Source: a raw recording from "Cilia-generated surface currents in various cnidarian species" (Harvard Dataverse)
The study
The authors filmed live cnidarians of many groups (corals, anemones, octocorals, hydrozoans, jellyfish and others) after applying a concentrated suspension of fluorescent beads, to trace any water movement along the body surface. There are usually three specimens or colonies per species; no treatments or controls are recorded.

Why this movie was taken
It is one of three recordings of Cirrhipathes cf. spiralis, a whip black coral with an unbranched axis bearing six-tentacled polyps. Magnified colour video under red fluorescence lighting, one view. Bright dots, clumps and clouds are 63-75 µm beads (discs when out of focus); cilia are not labelled and no tissue stain is recorded. The time of bead application and the animal's orientation are unknown. The 300 frames, 0.1668 s apart, cover 3.0 to 52.9 s of a 113 s video; one frame in 5 was kept and dark margins cropped. Scale is roughly 22 µm/pixel (inferred). The round black border is the edge of the optics. Beads can also move by sinking, leftover flow or the animal's own movements, and can stick in mucus; whole-view shifts and focus or brightness changes may come from the camera or operator.

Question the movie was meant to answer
Do beads move relative to the coral surface, and if so where, in which direction and how fast?

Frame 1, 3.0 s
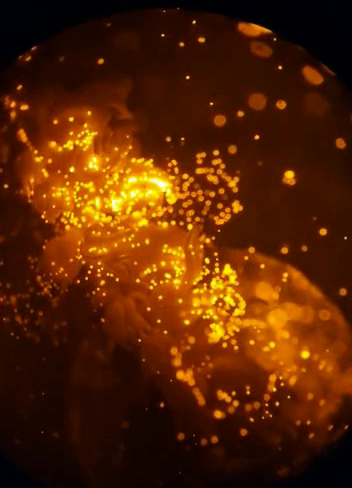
This whip black coral is a colony of small polyps joined by a thin living tissue over an unbranched, thorny skeleton. Each polyp carries six tentacles, which black corals generally cannot fully retract, around a mouth raised on an oral cone. In other work, black corals catch prey with stinging cells and mucus, and in many corals beating cilia on the epidermis move water and mucus along the surface, bringing particles to the mouth or clearing them away. The beads test whether this colony's surface does the same: steady travel along the tissue, distinct from sinking or ambient drift, would point to ciliary transport.

At this moment the colony carries a heavy, uneven bead load. Fleshy lobes and folds, probably polyp bodies and tentacles, hold scattered beads, and the densest accumulation forms a curved band over one lobe, perhaps around an oral cone or in a fold. Beside it, dozens of beads cluster beyond the tissue edge while the water farther out is sparsely seeded, so they may be hanging in mucus, resting on an out-of-focus tentacle or simply loose. A second dense cluster lies farther along the colony. One frame cannot show whether cilia are moving any of them; that needs bead displacement relative to the tissue.

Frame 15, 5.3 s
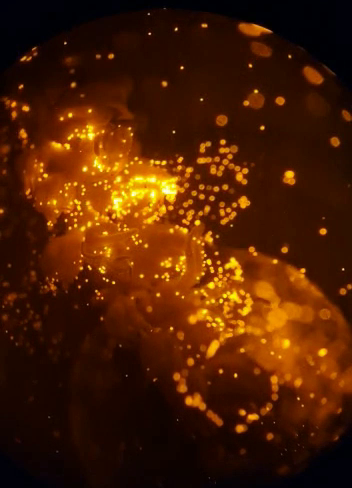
The colony's surface is carrying beads outward in ordered streams. Over the banded upper lobe, beads file in parallel along the lobe's contour to its outer edge at about 0.15 mm/s (fastest about 0.25), and a similar stream crosses the lower lobe at about 0.17 mm/s. On the lobe next to the band, a few beads climb its margin along an arc. The tissue beneath barely moves, while sharper beads in open water travel at 0.3-0.4 mm/s on other headings. Neither bending nor sinking explains surface streams like these; ciliary transport is the likeliest driver, though leftover flow wrapping the lobes is possible.

Beyond the upper lobe, the cloud spreads outward at about 0.1 mm/s, which weakens the idea that it rests on a tentacle. The curved band has two parts: its inner row stays fixed while beads slide along its outer crescent.

Farther along, the second cluster loosens, an elongated clump separates, and a string of beads slides along the rim of a dark hollow at about 0.2 mm/s. The clump and string travel as units, probably bound by mucus.

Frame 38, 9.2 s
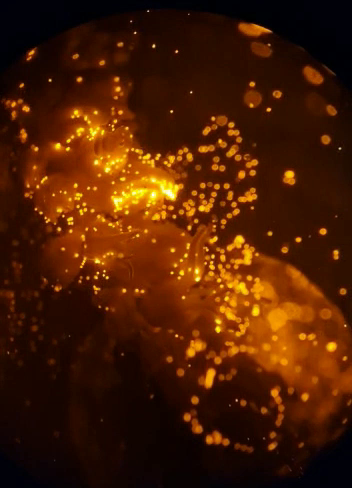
The colony keeps sweeping beads along the same surface routes, as a sustained surface current would. Beads still stream over the banded upper lobe at about 0.15 mm/s, essentially all toward its outer edge, and over the lower lobe at about 0.18 mm/s. On the lobe beside the band, more beads join the arc up the margin at about 0.13 mm/s. The fold beside the slender tentacle has lost much of its bead cluster, with some beads now along the tentacle's margin. The curved band's outer crescent thins while its inner row stays put, perhaps trapped in mucus, a fold or tissue.

Beyond the upper lobe, the cloud's outer beads advance at about 0.1 mm/s, but those in its middle have nearly stopped.

Farther along, the second cluster splits: some beads move outward, while others head toward the hollow. The elongated clump advances and the string rounds the rim at about 0.2 mm/s, both turning without breaking up, which supports mucus binding. Beads on the rim's opposite side drift the same general way at about 0.1 mm/s, so this is not a closed vortex. Steady, divergent motion past nearly still tissue favours ciliary transport, though residual flow remains possible.

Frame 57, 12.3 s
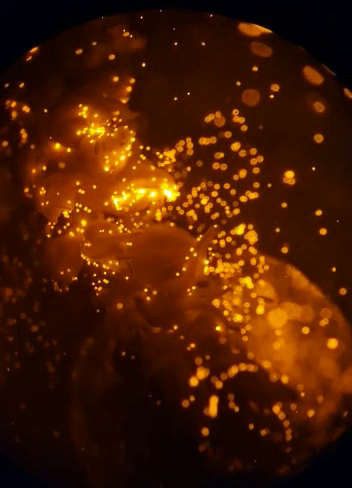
The polyps are now moving as well as transporting beads. The slender tentacle leans outward by several tenths of a millimetre, carrying beads along its margin, and nearby lobes shift slightly. Muscular bending could stir local water, but the surface streams hold their direction and speed throughout, at about 0.13 mm/s over the banded lobe, so that movement is unlikely to be their main driver. On the lobe beside the band, a row of beads climbs the outer margin at about 0.13 mm/s and curls over the tip, a turning path that open-water drift would not give. The curved band's outer crescent has largely slid to its outer end, leaving the fixed inner row.

The second cluster keeps dividing: its beads nearest the tentacle travel with the upper cloud at about 0.1 mm/s, while others feed a new arc along the hollow's near rim. Within the hollow, the elongated clump and the older string move away from the lobes at about 0.2 mm/s, and beads on the opposite side at about 0.1 mm/s. Sinking alone cannot explain these opposing streams; ciliary currents with mucus fit, though a slow residual eddy remains possible there.

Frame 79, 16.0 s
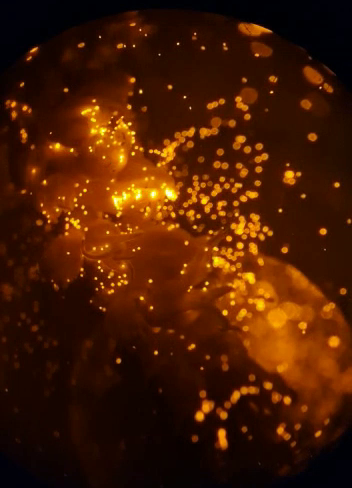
The colony's clearest transport now turns around one upper lobe. Beads climb its margin, arch over its tip and curl inward at about 0.12 mm/s, lining a rounded rim around a dark slit. The slit and rim, about 0.3-0.4 mm across, could be a mouth on its oral cone. Beads still stream outward over the banded lobe beside it at about 0.14 mm/s. In other black corals, ciliary flow rises to the mouth and spreads sideways to the tentacles (PMC13319206), and this pattern is similar.

Beyond the lower lobes, the new arc does not track the hollow's rim, as I implied earlier. Its beads keep their curved order and move away together at about 0.2 mm/s, as does the elongated clump ahead, so a mucus strand or a shared current could carry them.

Beyond the upper lobe, the cloud's outer beads slow to about 0.06 mm/s, as expected where a surface-driven current weakens offshore, though fading residual flow would look similar. Beads near the tentacle travel at about 0.1 mm/s, and a chain lengthens from the lobe's edge into the cloud.

The slender tentacle leans farther out, and a lower fold changes shape, so muscle may redirect beads locally.

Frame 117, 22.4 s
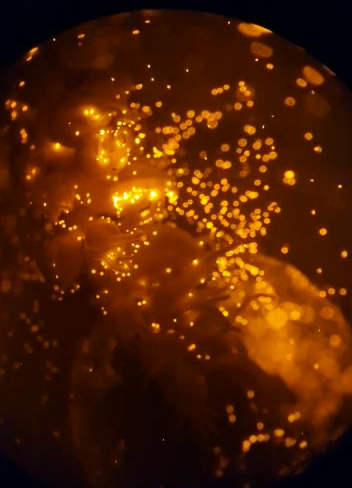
The colony's surface transport continues while the stream beyond the lower lobes runs out of beads. Over the banded upper lobe beads still file outward at about 0.13 mm/s, and others follow the fold below it at about 0.14 mm/s. On the neighbouring lobe, beads circle the slit at about 0.1 mm/s, some tightening to within 0.2 mm of its centre, as flow at a mouth might do.

The curved strand, a trailing pair and isolated beads leave the hollow roughly in parallel at about 0.2 mm/s. Because lone beads keep pace with the strand, moving water probably carries both; mucus may hold the strand together. Beads on the lobe bordering this flow stay put, probably stuck. With little replenishment behind the strand, residual flow remains a real alternative to ciliary pumping there.

Beyond the upper lobes, the cloud creeps outward at about 0.05 mm/s, while the curved band's outer end breaks into separate beads at the lobe margin, so its load is not wholly trapped.

Between the lower polyp lobes, beads shift about half a millimetre and gather along a fold as the tissue changes shape. Muscular folding or local ciliary transport could do this; no bead is seen being swallowed.

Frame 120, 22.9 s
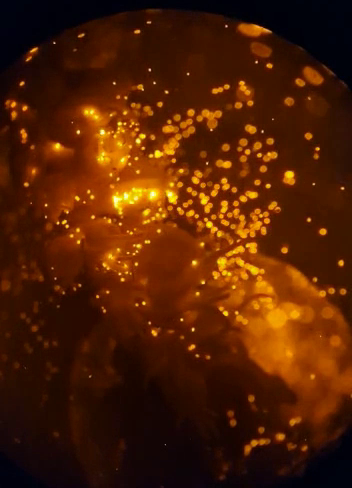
Several transport regimes show side by side: slow spreading beyond the upper lobes, surface streams over the tissue, and faster movement that need not come from the colony. The cloud creeps outward at under 0.1 mm/s and the curved band keeps its load, while beads on the lobes move at about 0.1 mm/s and the strand and its neighbours leave the lower lobes at about 0.2 mm/s. Well away from the lobes, and across the bright mass beside them, isolated beads travel at about 0.3-0.5 mm/s in broadly the same direction as the strand, passing beads that barely move. They probably lie at another depth, sinking or riding a bulk current. That shared direction weakens the case for ciliary pumping of the lower stream, but not of the upper surface streams, which run on a different heading.

Over the lower polyp lobes, one bead crosses sideways at about 0.3 mm/s while a near neighbour heads outward at a similar speed, and others between them stay fixed. Such local divergence fits ciliary currents or flow around folds; the fixed beads are probably stuck in mucus or on tissue.

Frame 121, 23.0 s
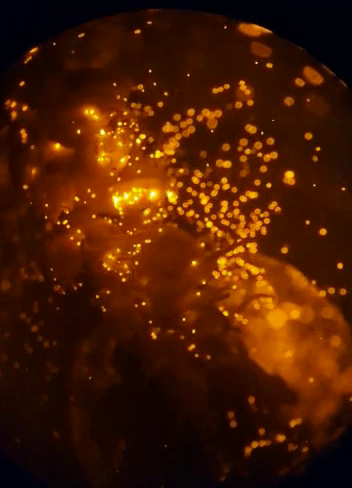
The colony shows no new behaviour over this sixth of a second. Its lobes and slender tentacle hold their shape, the curved band keeps its load, and the upper cloud does not measurably advance, as expected at 0.1 mm/s or less. The strand's neighbours still leave the lower lobes at about 0.2 mm/s.

Over the lower polyp lobes, the sideways bead continues at roughly 0.3 mm/s while its neighbour still heads outward at about 0.25-0.3 mm/s. Because the surrounding tissue and several other beads stay put, muscular bending or a whole-view shift is an unlikely cause; a local current, ciliary or otherwise, remains plausible. Nearer the bright mass, another small bead moves outward at a similar speed and closes on a pair that stays fixed. It may belong to the faster water layer rather than the surface, so local divergence here is weaker evidence for cilia than the ordered streams over the upper lobes.

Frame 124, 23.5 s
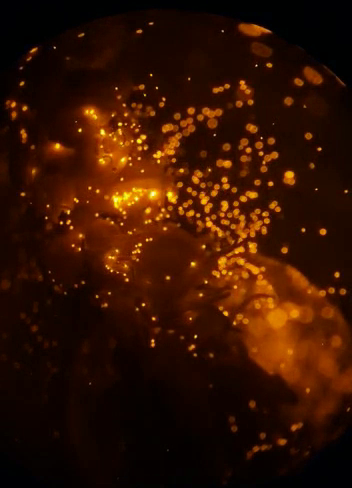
The colony's surface stays still while beads near its lower polyp lobes part ways, so tissue bending cannot account for this motion; the view dims, but that moves nothing. One bead keeps crossing sideways toward the bright mass at about 0.3 mm/s. A tight pair moves outward at a similar speed, while a bead just beside it goes the other way, obliquely back toward the lobes, at about 0.2 mm/s. Opposed paths so close together fit small eddies or ciliary flow around the folds, although different depths remain possible. Other beads stay fixed, probably stuck.

Farther out, isolated beads beyond the upper cloud and over the bright mass share one direction at about 0.3-0.5 mm/s. Parallel travel in such separate places, past fixed beads, strengthens the case for sinking or bulk flow there. The strand still leaves at about 0.2 mm/s, but a faint bead appearing in the hollow seems to drift the opposite way, hinting at recirculation. The upper cloud and curved band barely change.

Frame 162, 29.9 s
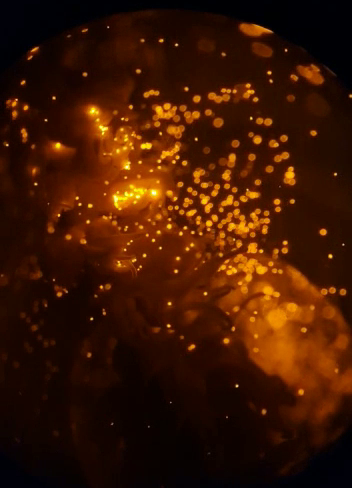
The colony's lower lobe now carries a clear surface stream. Beads leave the fold where they had gathered and cross the neighbouring lobe in nested, nearly parallel arcs, almost all outward, at about 0.16 mm/s (fastest about 0.27). They follow the lobe's contour as individuals rather than as one mucus sheet, and they cut across the heading of the fast beads in open water, so ciliary transport is the likeliest driver. At first, beads ring a dark, slit-like furrow in the fold, and some glow diffusely as if tissue partly covers them; the fold ends thinly loaded, with fine curved tissue edges showing. A muscular shift may have helped free the rest.

On the upper lobe, beads keep circling the slit at roughly 0.05-0.1 mm/s.

The older strand leaves the hollow, and only scattered small beads follow. The lobes did not sustain that stream, which favours a brief export or residual flow there.

Beyond the upper lobes, the cloud's outer beads advance at about 0.05 mm/s, while a chain moves along the upper edge. The curved band remains the most tightly held load, bound by mucus or enclosed in a fold.

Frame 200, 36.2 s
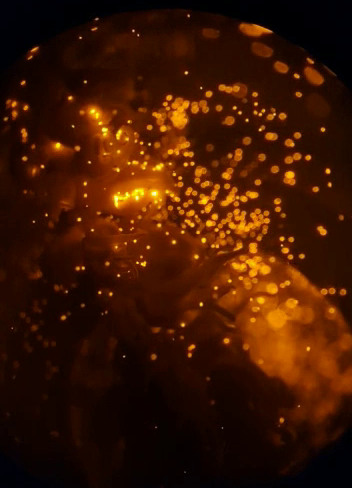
One upper polyp appears to be drawing beads to its mouth while its outer slope sheds others. Beads climb the lobe and circle the slit-bearing ring, about 0.3-0.4 mm across, at roughly 0.1 mm/s, spiralling inward; three travel round together as a row. At about 35.5 s one bead fades away at the slit's edge, possibly swallowed, though a fold could hide it. Other beads slide off the lobe's base and join the outward stream at about 0.1 mm/s. The lower lobe's arcing stream also continues, at about 0.16 mm/s. Persistent, contour-following paths like these fit ciliary currents better than decaying flow. The curved band stays fixed.

Just off this lobe, two bead groups drift together into one clump at about 0.05 mm/s. Mucus could be gathering them, although overlap in depth could look similar. The upper cloud is no longer one spreading body: its upper half still creeps outward at about 0.05 mm/s, while its lower half has practically stopped, so those beads have probably settled or caught in mucus. Small, sharper beads pass at about 0.3 mm/s, probably at another depth.

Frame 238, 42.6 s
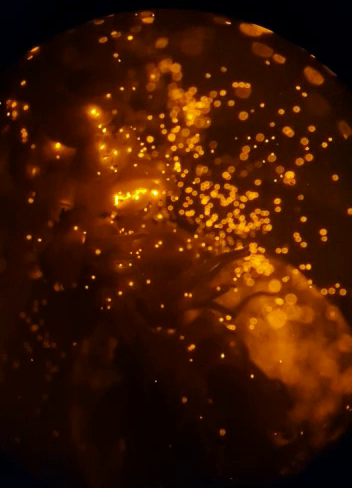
The upper polyp keeps taking beads in at its ring while the lobes export others. The row of three beads rounds the ring from about 36 to 40 s, closes on the slit and dwindles to one by 42.6 s, and another bead fades out at nearly the same spot at about 37.9 s. The ring stays recognisable, so repeated loss at one point is hard to blame on focus and suggests a working mouth, although a covering fold is not excluded. Beads keep streaming outward over the banded lobe at about 0.1 mm/s and in arcs over the lower lobe at about 0.18 mm/s.

From about 38 s, an arc of blurred beads emerges beyond the upper lobes and advances at roughly 0.14 mm/s, joining the edge of the gathering clump. A tentacle swinging at another depth could carry these beads, or mucus could bind them. The clump itself enlarges and travels outward at about 0.05 mm/s. The cloud's lower half stays stalled and the curved band remains held.

Slender dark processes, perhaps tentacles, change their curve across the bright mass, where beads bunch more tightly, so muscular movement may be redistributing beads here too.

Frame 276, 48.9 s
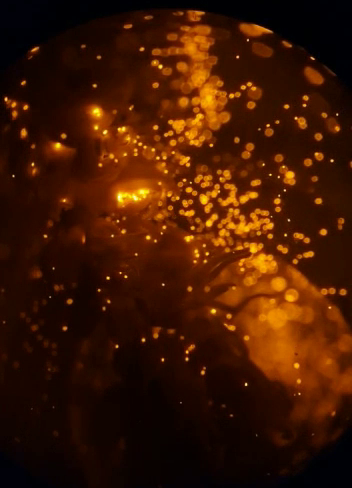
The colony is still exporting beads from its upper lobes, now as one long stream beside a stalled patch, while its probable mouth goes on receiving others. At about 44 s the last bead of the earlier row fades at the ring's slit, and from about 45 s new beads climb the lobe and reach the ring at about 0.1 mm/s. The arcing stream over the lower lobe continues at about 0.15 mm/s.

Beyond the lobes, the blurred arc's front moves at about 0.1 mm/s and the denser clump behind at about 0.04 mm/s, joining into a continuous column that reaches the edge of the view. This stretching makes my earlier idea of a tentacle carrying the arc less likely; a mucus strand or flow at another depth fits better. Loose beads nearest the lobes gather at the column's base.

Between about 46.7 and 47.9 s, the curved band's outermost bead dims and vanishes in place, as does a bead at the lobe edge, while the inner row stays put. Tissue probably covers them or draws them inward in depth, so the band may lie inside a fold rather than on open surface.

A few beads line the hollow's rim, only a trickle compared with the earlier stream.

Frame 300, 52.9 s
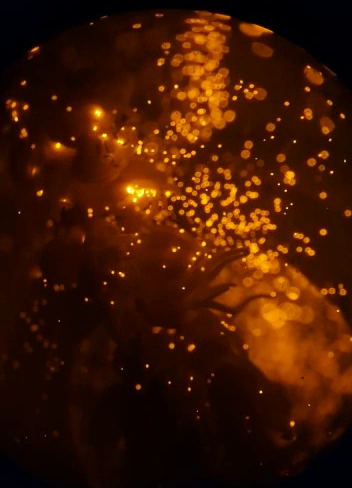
The polyps reshape their upper lobes while surface transport carries on. The held band shifts toward the lobe margin by about 0.2 mm and its beads rearrange, while separate beads at that margin gather into one bright spot; contraction and folding, perhaps with mucus, would explain that bunching. On the neighbouring lobe, a pair of beads is carried about 0.3 mm round the ring, another bead fades out at the slit at about 51 s, and loose beads collect just outside. Repeated disappearance at one point strengthens the reading of a mouth taking in beads. Beads still arc outward over the lower lobe at about 0.14 mm/s, whereas movement over the banded lobe has weakened to about 0.08 mm/s.

Beyond the lobes, the long column widens but advances at only about 0.05 mm/s, and the stalled patch stays put. Small sharp beads pass inward beside the column, and others cross the hollow and bright mass, all at about 0.3 mm/s and in broadly the same direction. This shared motion again suggests sinking or steady bulk flow. The slow, opposite-moving column could be beads handed on from the ciliated surface or decaying residual flow; this recording does not settle which.

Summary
The colony cleared most beads from its polyp lobes over about 50 s, largely along persistent surface routes. At 3.0 s, beads crowded its lobes and folds. From the first seconds they streamed outward over the banded upper lobe (about 0.15 mm/s, weakening to about 0.08 by 52.9 s), and beads also crossed the lower lobe, in clear parallel arcs from about 24 s (about 0.16 mm/s). On another upper lobe beads climbed the margin and circled a slit-bearing ring at about 0.1 mm/s from about 12 s to the end; several spiralled in and faded at one spot, as if swallowed by a mouth. Off the lobes, beads formed a spreading cloud (about 0.1 mm/s, soon slowing) and a lower stream (about 0.2 mm/s), partly as strings probably bound by mucus. The lower stream emptied by about 30 s.

Polyp tissue moved too. The slender tentacle leaned outward by 12-16 s and folds changed shape. One curved band lost its outer crescent by about 16 s but held its inner row. From about 38 s, another bead group became a long column by 48.9 s, beside a stalled patch. Cilia probably drive the surface streams, with muscle and mucus contributing; cilia were not seen directly.

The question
Yes. Beads move relative to the coral along its surface: outward over the lobes at about 0.1-0.2 mm/s (fastest about 0.27), and around and into one ring at about 0.1 mm/s (5.3, 16.0, 29.9, 36.2 and 42.6 s). These paths follow the tissue, persist throughout and cross the heading of open-water beads, which keep one direction at about 0.3-0.5 mm/s, probably sinking or in bulk flow. Ciliary transport is therefore the likeliest cause. Other black corals have ciliary flow of about 0.3 mm/s that rises to the mouth and spreads to the tentacles (PMC13319206). Without a cilia-arrest control the driver is inferred, and the lower stream and late column could still be residual flow.

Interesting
1. Single beads fade at nearly the same point of the ring at about 35.5, 37.9, 43.9 and 50.9 s. Ingestion at a mouth is the likeliest reading, with moderate confidence; a covering fold is the alternative. Side views, or finding beads in the gut afterwards, would test it.

2. One lobe keeps its curved bead row while surface beads stream past. Its outermost bead vanished in place at 46.7-47.9 s, so the row may lie within a fold or already inside the polyp. The retention is clear; its cause is uncertain. Mucus staining and depth-resolved imaging would help.

3. Slender, curved processes lie across the bright mass from about 22 s and grow more distinct by 52.9 s. The polyps may be extending tentacles after disturbance or in response to particles. The slender tentacle's outward lean supports movement, but focus could contribute. Filming before and after adding beads, with bead-free water and food extract for comparison, would test this.

